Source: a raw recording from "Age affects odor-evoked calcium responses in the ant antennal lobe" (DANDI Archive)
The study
The authors image the antennal lobe of living clonal raider ants (Ooceraea biroi) during odour stimulation, to ask whether odour coding differs between young, nurse-like ants (about two weeks) and older, forager-like ants (about two months). Stimuli are five general odorants, two alarm pheromones or paraffin oil solvent.

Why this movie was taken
It is one of many recordings across ants, ages, odours and two concentrations (3% and 48%). Here a 60-day-old worker (ant4, 10 January 2023) receives 48% 3-hexanone, a general odorant, triggered from 2.4 to 7.4 s. Two-photon GCaMP6s reports calcium in Orco-positive olfactory sensory axons in the glomeruli. Right lobe; up is lateral, right is anterior. Top row: mean of 4 planes 25-70 µm deep; bottom: 4 planes 85-130 µm deep. Left: fluorescence, contrast set per row. Right: dF/F against the first 3 volumes (dark grey no change, brighter a rise, darker a fall). 40 volumes, 1.21 s apart, 0 to 47.18 s; 0.385 µm per pixel. Only 8 of 33 planes are used, so some glomeruli are missed; averaging and smoothing blur detail. Planes were aligned in x and y only, so depth shifts can cause mottling; bleaching is uncorrected.

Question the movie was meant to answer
Does fluorescence in the glomeruli change around the odour stimulus in this older ant and, if so, where, when and for how long?

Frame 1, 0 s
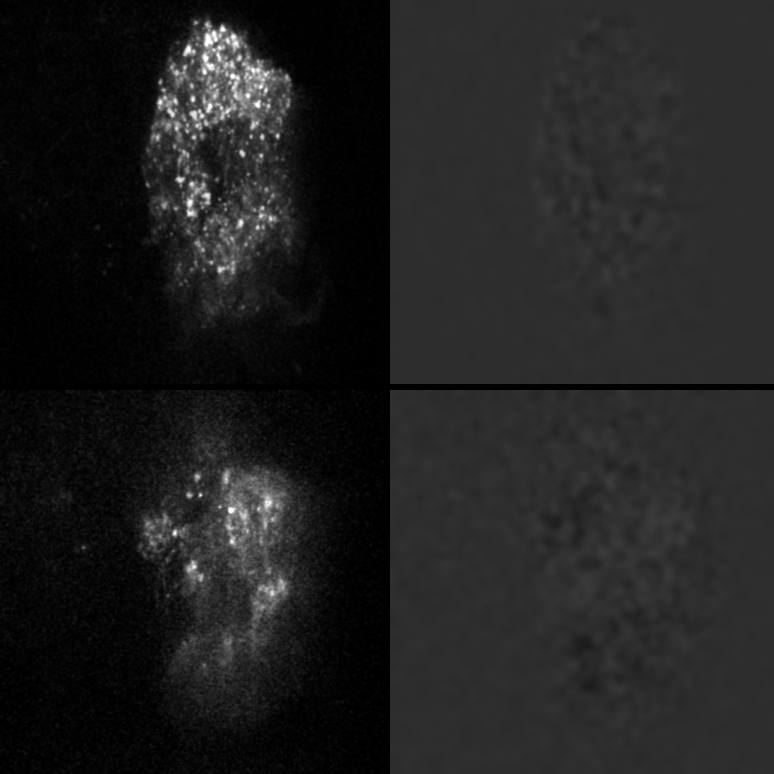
The scene is the antennal lobe, the ant's first olfactory relay, at rest before the odour arrives. Olfactory sensory neurons in the antenna send axons here. In insects generally, neurons sharing an odorant receptor converge on the same glomerulus, where they contact projection neurons and local interneurons. Clonal raider ants have about 500 glomeruli. Each receptor works with Orco as an odour-gated cation channel, so binding drives spikes that open calcium channels in the axon terminals. GCaMP6s therefore reports sensory input, with a slow decay, rather than the lobe's output.

Resting GCaMP6s marks dense, punctate terminals, probably swollen release sites, packed most brightly in the lateral part of the superficial lobe. They surround a dim core that is probably poor in Orco-positive endings. Deeper, the labelled axons form separate clusters, probably glomeruli or small groups of them, amid diffuse signal. Baseline brightness reflects indicator amount and depth as well as calcium, so it does not rank activity.

The dF/F is nearly flat at both depths, with weak mottling and no glomerulus-shaped rise. This volume belongs to its own baseline, so flatness is expected. The test is whether 3-hexanone, from 2.4 s, recruits a restricted set of glomeruli in this forager-aged worker, and for how long.

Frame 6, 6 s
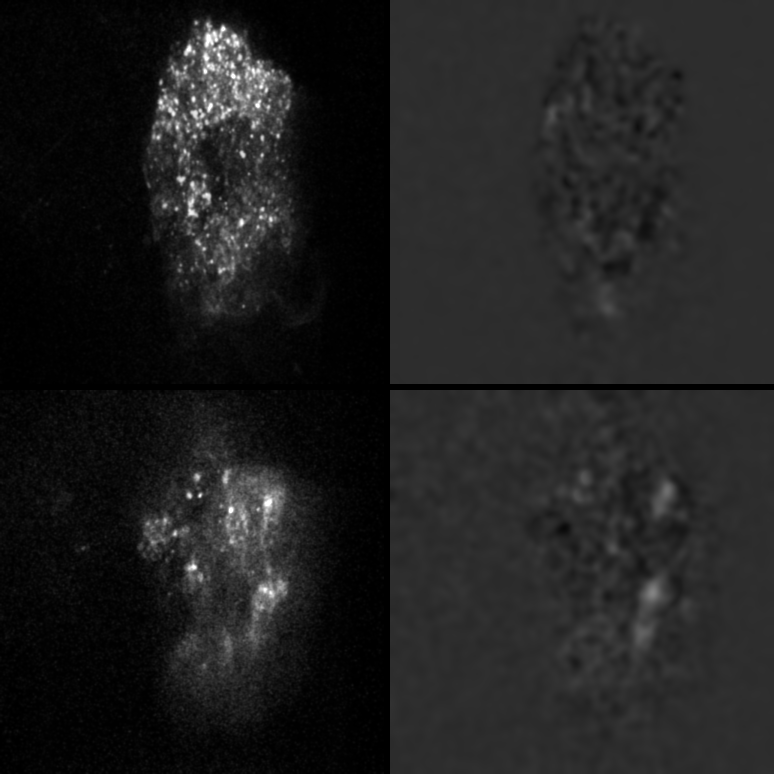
3-Hexanone has begun to recruit a small part of the sensory map. At 6 s, about 3.6 s after the trigger, calcium rises in two deep, anterior clusters, by about 30% in the more medial one, which trails further medially, and about 12% in the more lateral one. The clusters brighten where they lay at rest, so calcium entry into sensory terminals explains the rise better than movement. Both sites also start rising by 6 s in another 3-hexanone trial on this ant, but barely change then with isopropanol. Some of the delay is probably odour travelling to the antenna.

Earlier, at 3.6 and 4.8 s, one compact spot at the dim medial end of the superficial lobe rises by about 30%, then largely fades by 6 s. Neighbouring puncta hold their places, so tissue movement does not readily explain it, although the loss within one volume is quick for GCaMP6s. The same spot brightens at the same time with isopropanol in this ant, so it is not evidence of 3-hexanone coding. Airflow, input shared by both odours, spontaneous activity or a small local shift could produce it. Most of the sampled lobe shows no coherent rise.

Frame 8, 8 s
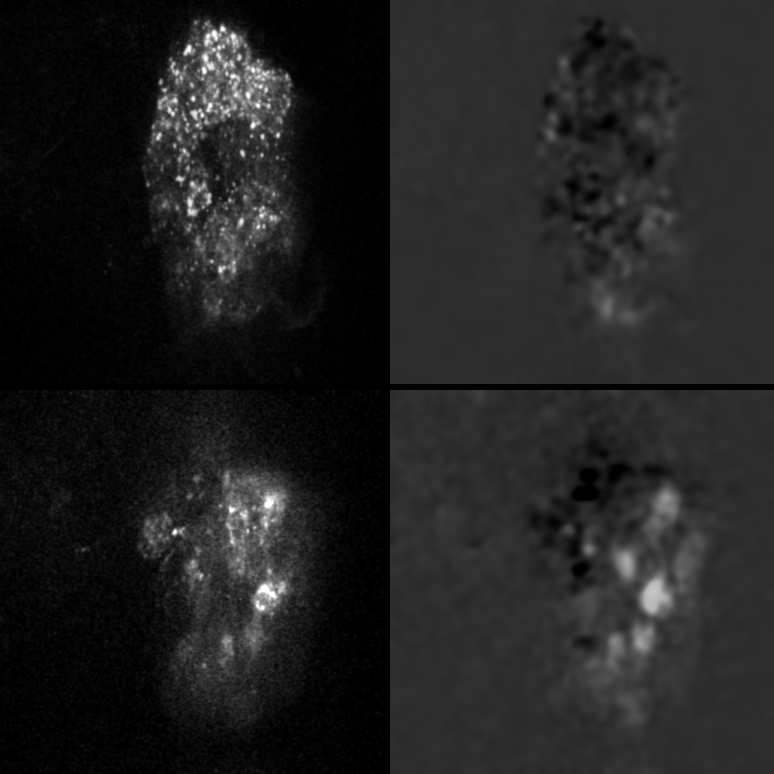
The odour-driven input is growing in a restricted group of deep, anterior glomeruli. At 7.3 s, late in the 3-hexanone pulse, the main deep cluster has risen about 60% and the more lateral one about 30%, and the one trailing medially becomes a separate spot. Fainter rises appear toward the lobe's centre and along its anterior flank. Superficial mottling is weak in that volume, so calcium entry into sensory terminals explains these rises better than movement. Several separate spots suggest several receptor types responding, probably as odour builds up at the antenna and GCaMP6s integrates spiking.

By 8.5 s, about 1 s after the trigger ends, the main cluster is up about 90% and the central spot about 55%, and another medial spot appears. Residual odour and slow indicator kinetics could sustain this. However, bright posterior-lateral puncta vanish abruptly while falls scatter across both depths, so the tissue probably shifted in depth; those falls are poor evidence for inhibition, and the newest spot is uncertain.

The superficial medial spot stays weakly raised, by about 15 to 20%. Because it also brightens with isopropanol, its return says little about 3-hexanone input.

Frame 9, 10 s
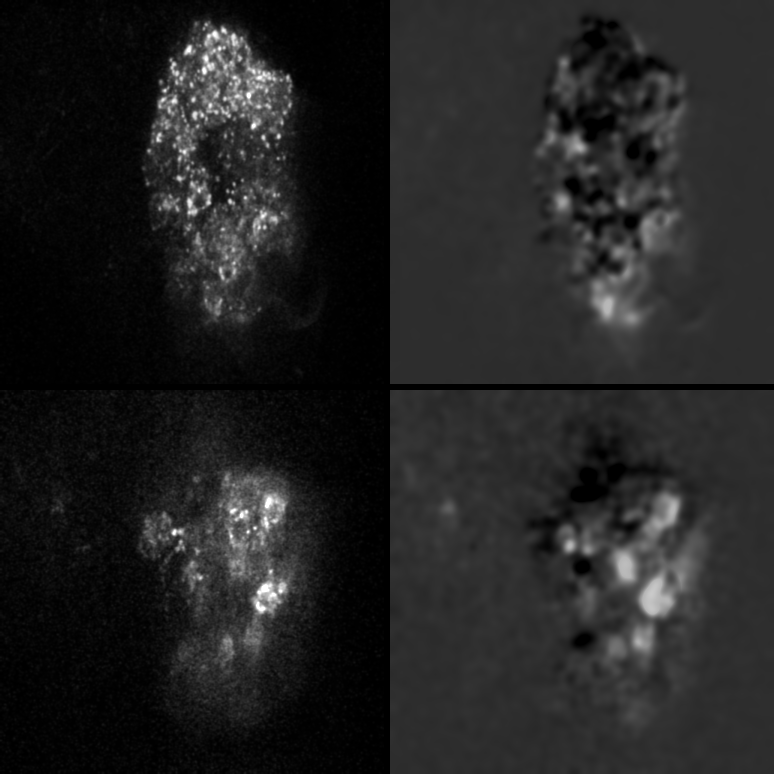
Sensory input is still building in the same restricted set of deep, anterior glomeruli at 9.7 s, about 2.3 s after the 3-hexanone trigger ends. The main cluster approaches a doubling of its resting fluorescence, the central spot climbs from about 55% to 85%, and the more lateral anterior cluster also strengthens. Lingering odour or continued receptor firing could drive this, while slow calcium clearance and GCaMP6s decay would help it outlast the pulse, so persistence alone does not prove continued spiking. The newest medial spot holds about a 33% rise, still too close to displaced tissue to count as a response.

In the superficial lobe, the medial spot strengthens and an anterior patch becomes clearer. That patch lies almost directly above the main deep cluster, so it may be the upper part of the same glomerulus or a responding neighbour. However, rises and falls now intermix across the superficial lobe and the punctate terminals are rearranged, so depth movement has worsened and inflates these changes. Two superficial posterior spots appear abruptly in this same volume, and a deep posterior rise beside bright puncta; similar posterior rises occur with isopropanol in this ant, so they are probably not responses to 3-hexanone.

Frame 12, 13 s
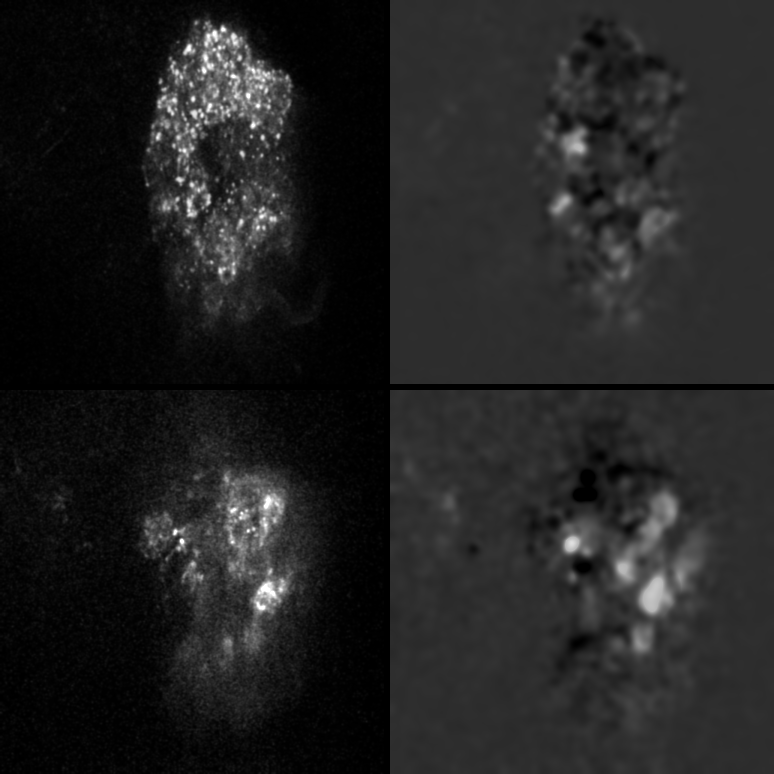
The responding glomeruli are beginning to separate by how long their calcium stays high. The main deep cluster reaches its highest level, about 107%, at 10.9 s and is still up about 97% at 13.3 s, about 6 s after the trigger ends. Over the same volumes the central deep spot slips from its peak of about 85% to 66%, and the more lateral cluster, the spot medial to the main cluster and the superficial anterior patch lose about a fifth to a quarter of their rises. The doubtful newest spot has largely gone. All these axons carry the same indicator, so GCaMP6s decay alone does not easily explain the difference. Receptors that release 3-hexanone slowly or respond to lower residual odour could prolong firing in some axon types, though larger calcium loads would also clear later.

The superficial medial spot fades from about 55% almost to baseline, but superficial mottling eases over the same interval as the tissue settles, so this is not a reliable measure of a short response. Two superficial posterior spots and a deep posterior one persist. The deep one adjoins a fixed fall, suggesting displaced bright puncta, and a matching rise occurs there with isopropanol, so a late response to 3-hexanone is unlikely.

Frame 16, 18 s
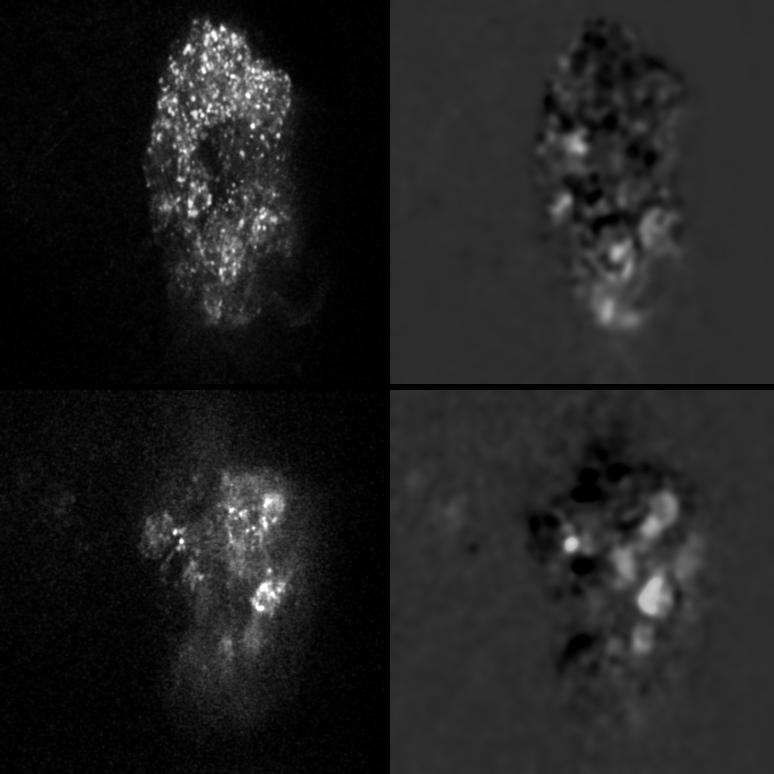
Sensory input to the deep, anterior glomeruli outlasts the odour by a long margin. At 18.2 s, almost 11 s after the trigger ends, the main cluster is still up nearly 90%, and the more lateral one and the superficial anterior patch remain raised. The central deep spot declines gradually over these volumes, from about 67% to 49%. Slow GCaMP6s decay alone would probably have lowered the main cluster more by now, so residual 3-hexanone or continued receptor firing may contribute. The whole ring of terminals in the cluster stays bright together, which a depth offset would not easily produce.

The superficial medial spot returns at 15.7 s, is back at baseline at 16.9 s and is bright again at 18.2 s. At 18.2 s its neighbouring puncta are rearranged and mottling has grown, so tissue moving through the sampled planes explains that brightening. At 15.7 s the neighbours barely change, so a brief burst of activity cannot be excluded, though the loss within one volume is quick for GCaMP6s. Either way the spot does not track the odour. The fixed posterior rise-and-fall pair also fits displacement, and the deeper falls at 18.2 s are not good evidence of inhibition.

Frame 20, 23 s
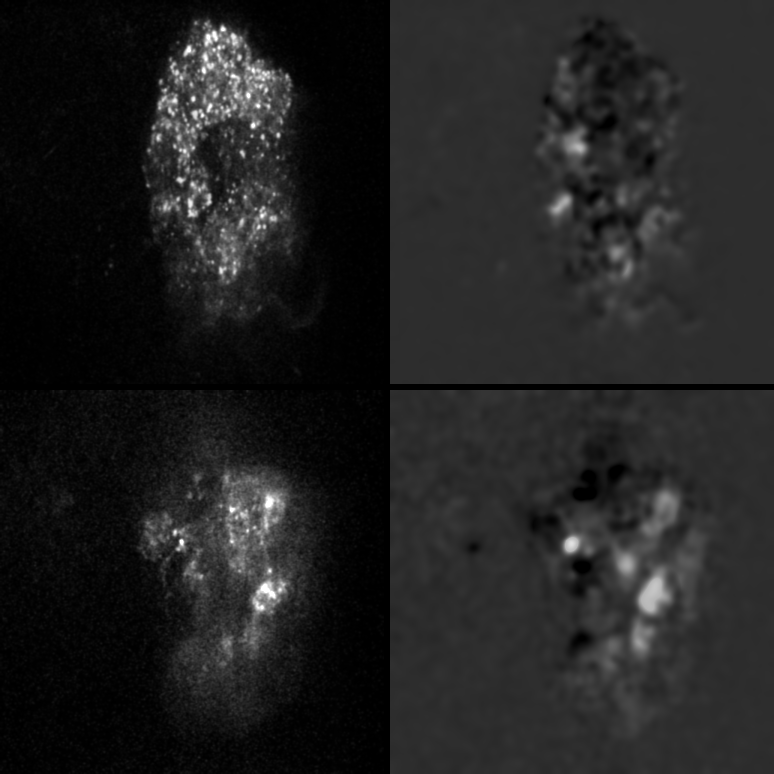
Calcium is clearing unevenly from the responding sensory axons. At 23.0 s, about 15.6 s after the trigger ends, the main deep cluster is still up more than 85%, while the more lateral one has dimmed modestly and the superficial anterior patch has fallen from about 23% to 14% over the last two volumes. The patch was still bright at 19.4 s, when the curved medial process had been pushed slightly sideways, so displacement alone does not easily explain its later fade. That weakens the idea that patch and deep cluster are one glomerulus. The main cluster's persistence again suggests input or residual odour beyond slow GCaMP6s decay.

The superficial medial spot loses most of its rise within one volume at 19.4 s, stays faint, then disappears at 23.0 s. Its surroundings remain rearranged and the nearby process shifts at both drops, so movement accounts for these changes better than repeated firing. The central deep spot is compact and slightly brighter again, so part of its earlier dimming was probably displacement. The fixed posterior rise-and-fall pair persists, as displaced puncta would.

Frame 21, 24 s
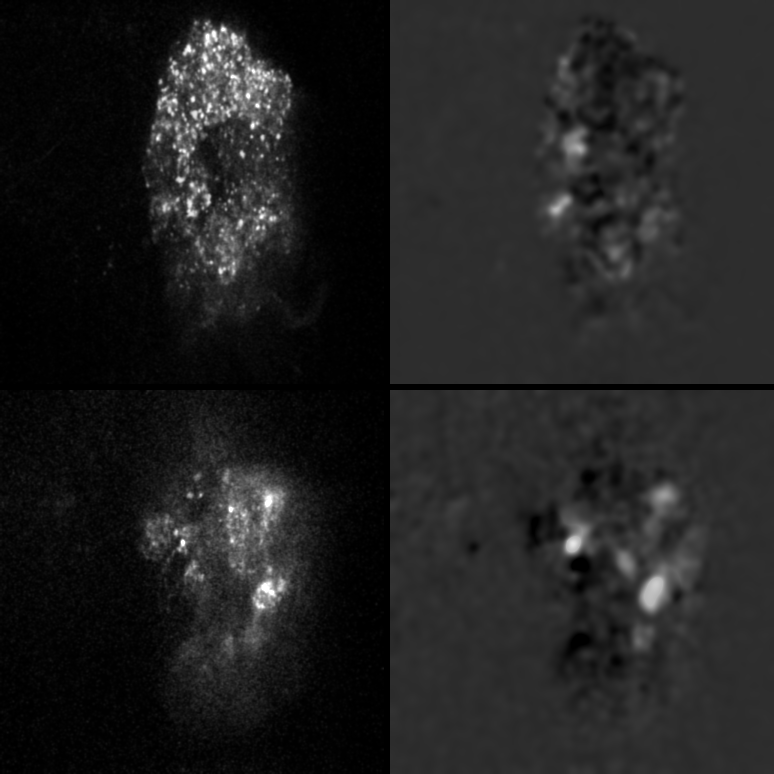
The strongest deep, anterior glomerular cluster keeps its raised calcium at 24.2 s, almost 17 s after the 3-hexanone trigger ends, while its neighbours lose signal. The spot medial to it drops sharply within one volume, the central spot dims and narrows, and the more lateral anterior cluster shrinks to a smaller core.

These losses should not yet be read as calcium clearing. In the same volume, bright posterior-lateral puncta return to the deep planes and the falls beside them shrink, so the tissue has moved in depth again. Calcium clearance would probably be more gradual than the medial spot's drop.

The main cluster stays bright through this movement, which modestly favours lingering receptor drive or slow clearance over a simple depth artefact. The posterior rise-and-fall pair also survives, however, so persistence alone is not proof. The superficial anterior patch remains weak, consistent with its earlier fade, and no new group of axons is clearly recruited.

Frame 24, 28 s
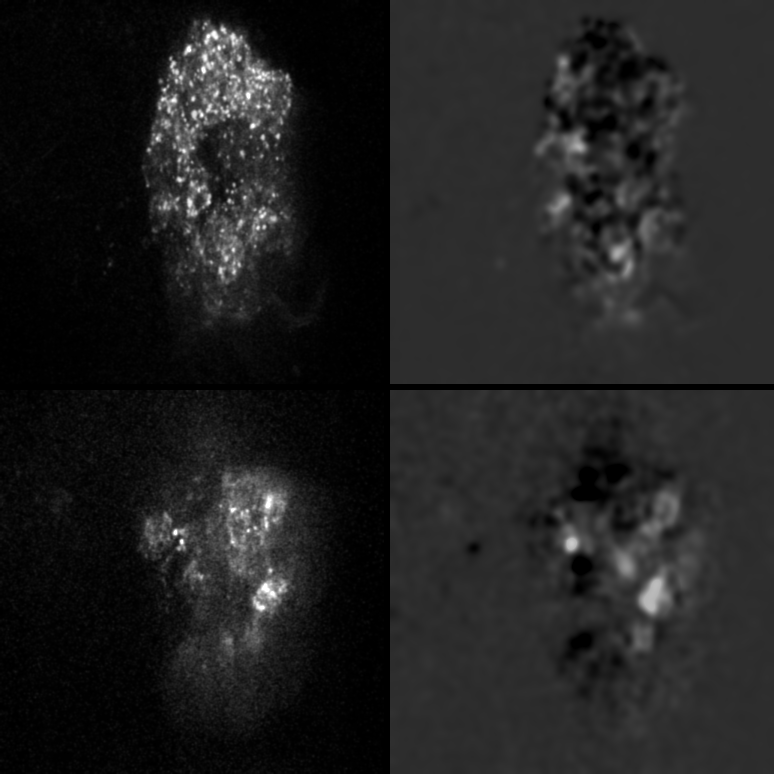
Calcium is probably clearing from the weaker responders while the strongest deep, anterior glomerular cluster stays raised. Mottling is low at both depths at 25.4 s, so the tissue is probably close to its baseline position. In that volume the main cluster remains bright, which strengthens the case for lingering receptor drive or slow clearance. The more lateral cluster is dimmer and the superficial anterior patch nearly flat, so both losses now look more like real decay than displacement. The central deep spot and the one medial to the main cluster persist weakly.

By 27.8 s, about 20 s after the trigger ends, depth movement returns: posterior-lateral puncta leave the deep planes, leaving falls, and mottling spreads through the superficial lobe. The superficial medial spot reappears with it, so it is not a renewed odour response. The main cluster's slightly smaller, irregular core is equally ambiguous. Posterior rises at both depths outlasted the calm volumes before shrinking, so their origin stays unresolved.

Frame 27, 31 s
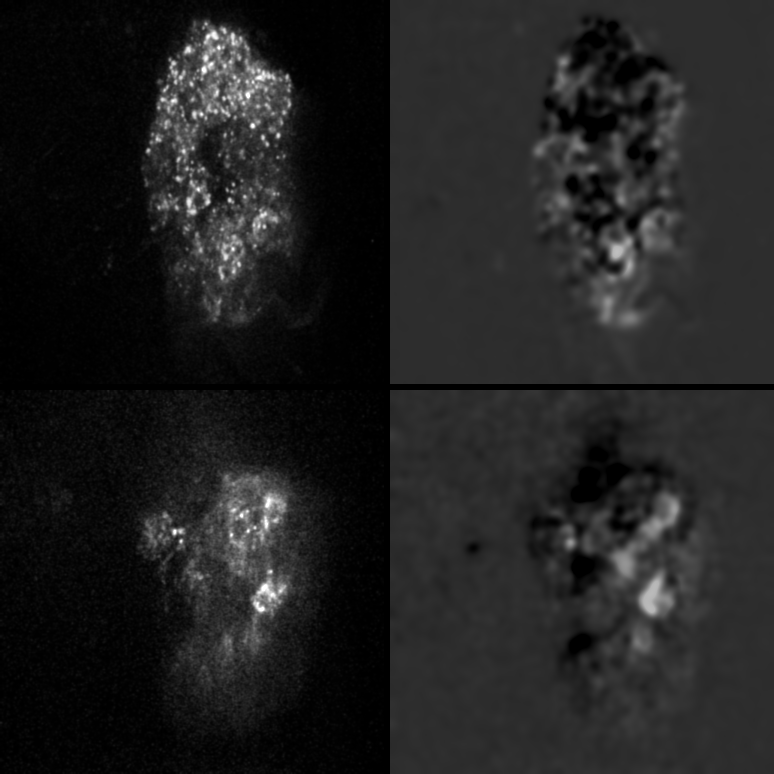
The strongest deep, anterior glomerular cluster still holds raised calcium at 31.5 s, about 24 s after the 3-hexanone trigger ends, and changes little from volume to volume. Lingering odour or receptor firing, slow calcium clearance or a lasting depth offset all remain possible.

The other apparent recoveries are probably not renewed sensory input. Superficial mottling eases at 29.0 s, when the anterior patch and medial terminals show only faint rises. By 31.5 s, both brighten as falls deepen among the lateral terminals, so tissue has probably moved through the sampled planes again. In the deep lobe, the more lateral cluster strengthens and a band links it toward the central spot, against persistent nearby falls. This recovery weakens my earlier reading of the lateral cluster's dimming as calcium clearance.

The two superficial posterior spots survive the calmer volume, then fade; the deep posterior spot also shrinks beside its persistent fall. Displacement still explains these better than a late odour response.

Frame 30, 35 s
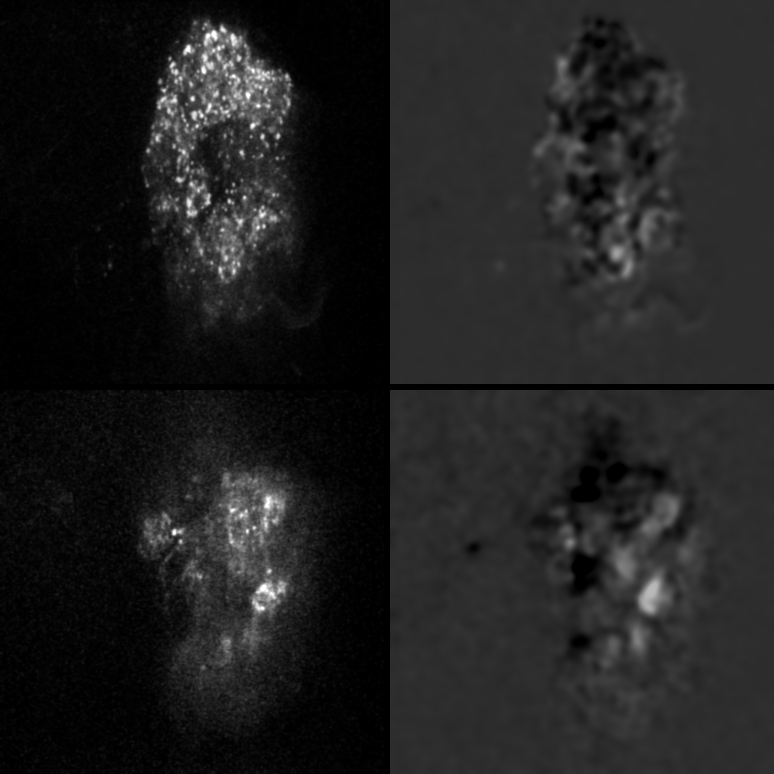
The strongest deep, anterior glomerular cluster still carries raised calcium at 35.1 s, nearly 28 s after the 3-hexanone trigger ends, though its rise is down to about 60%, a little over half its peak. The more lateral cluster and the band toward the central spot also weaken over these volumes. Calcium is probably clearing slowly from all these axons. However, superficial mottling eases and the deep posterior-medial fall shrinks over the same interval, so returning tissue could account for some of the loss.

The superficial medial terminals lose nearly all their rise within one volume, by 32.7 s, recover slightly at 33.9 s, then fade again. The brightening they lose coincided with the strongest rearrangement of surrounding puncta, which supports movement over repeated firing. The anterior patch halves, from about 20% to 9%, and a compact spot just lateral to the medial terminals fades by about a third. That spot sits among mixed rises and falls, so it is not a clear odour response. A second compact spot, about 14 µm further lateral, begins to rise at 35.1 s, too late to follow the odour directly. The faint deep medial spot lies where the doubtful one appeared at 8.5 s and has flickered since, so it remains uncertain.

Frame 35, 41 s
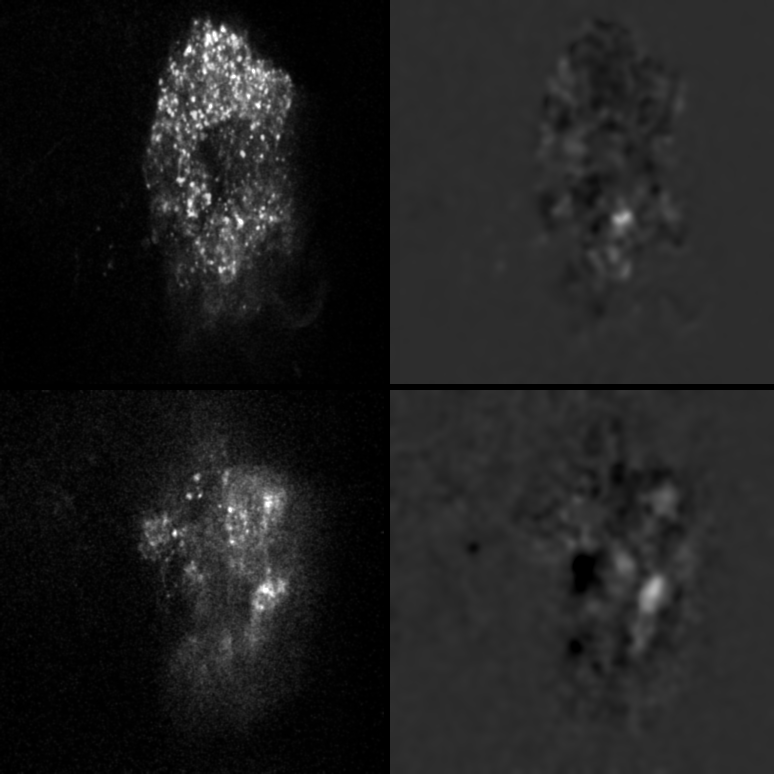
Calcium is clearing slowly from the strongest deep, anterior glomerular cluster, which is still up about 49% at 41.1 s, almost 34 s after the 3-hexanone trigger ends, but has now lost about half of its peak rise. The tissue is partly returning to its baseline depth: superficial mottling eases sharply at 39.9 s, and posterior-lateral puncta reappear in the deep planes as the falls there shrink. Because the cluster's whole ring of terminals stays bright as the tissue settles, lingering input or slow clearance explains it better than a depth offset.

As the tissue settles, the more lateral cluster shrinks, the central spot becomes fainter and the superficial anterior patch disappears. Their recovery near 31 s was therefore probably mostly displacement, which partly restores my earlier reading that calcium was clearing there.

The superficial medial terminals brighten at 36.3 and 38.7 s but vanish in the volumes after each, faster than GCaMP6s would be expected to decay, so movement is likelier than firing. The more lateral of the two compact superficial spots, first visible at 35.1 s, strengthens to about 55% by 39.9 s and stays there, while the one beside the terminals fades; displaced bright puncta or spontaneous activity seem likelier than a delayed odour response.

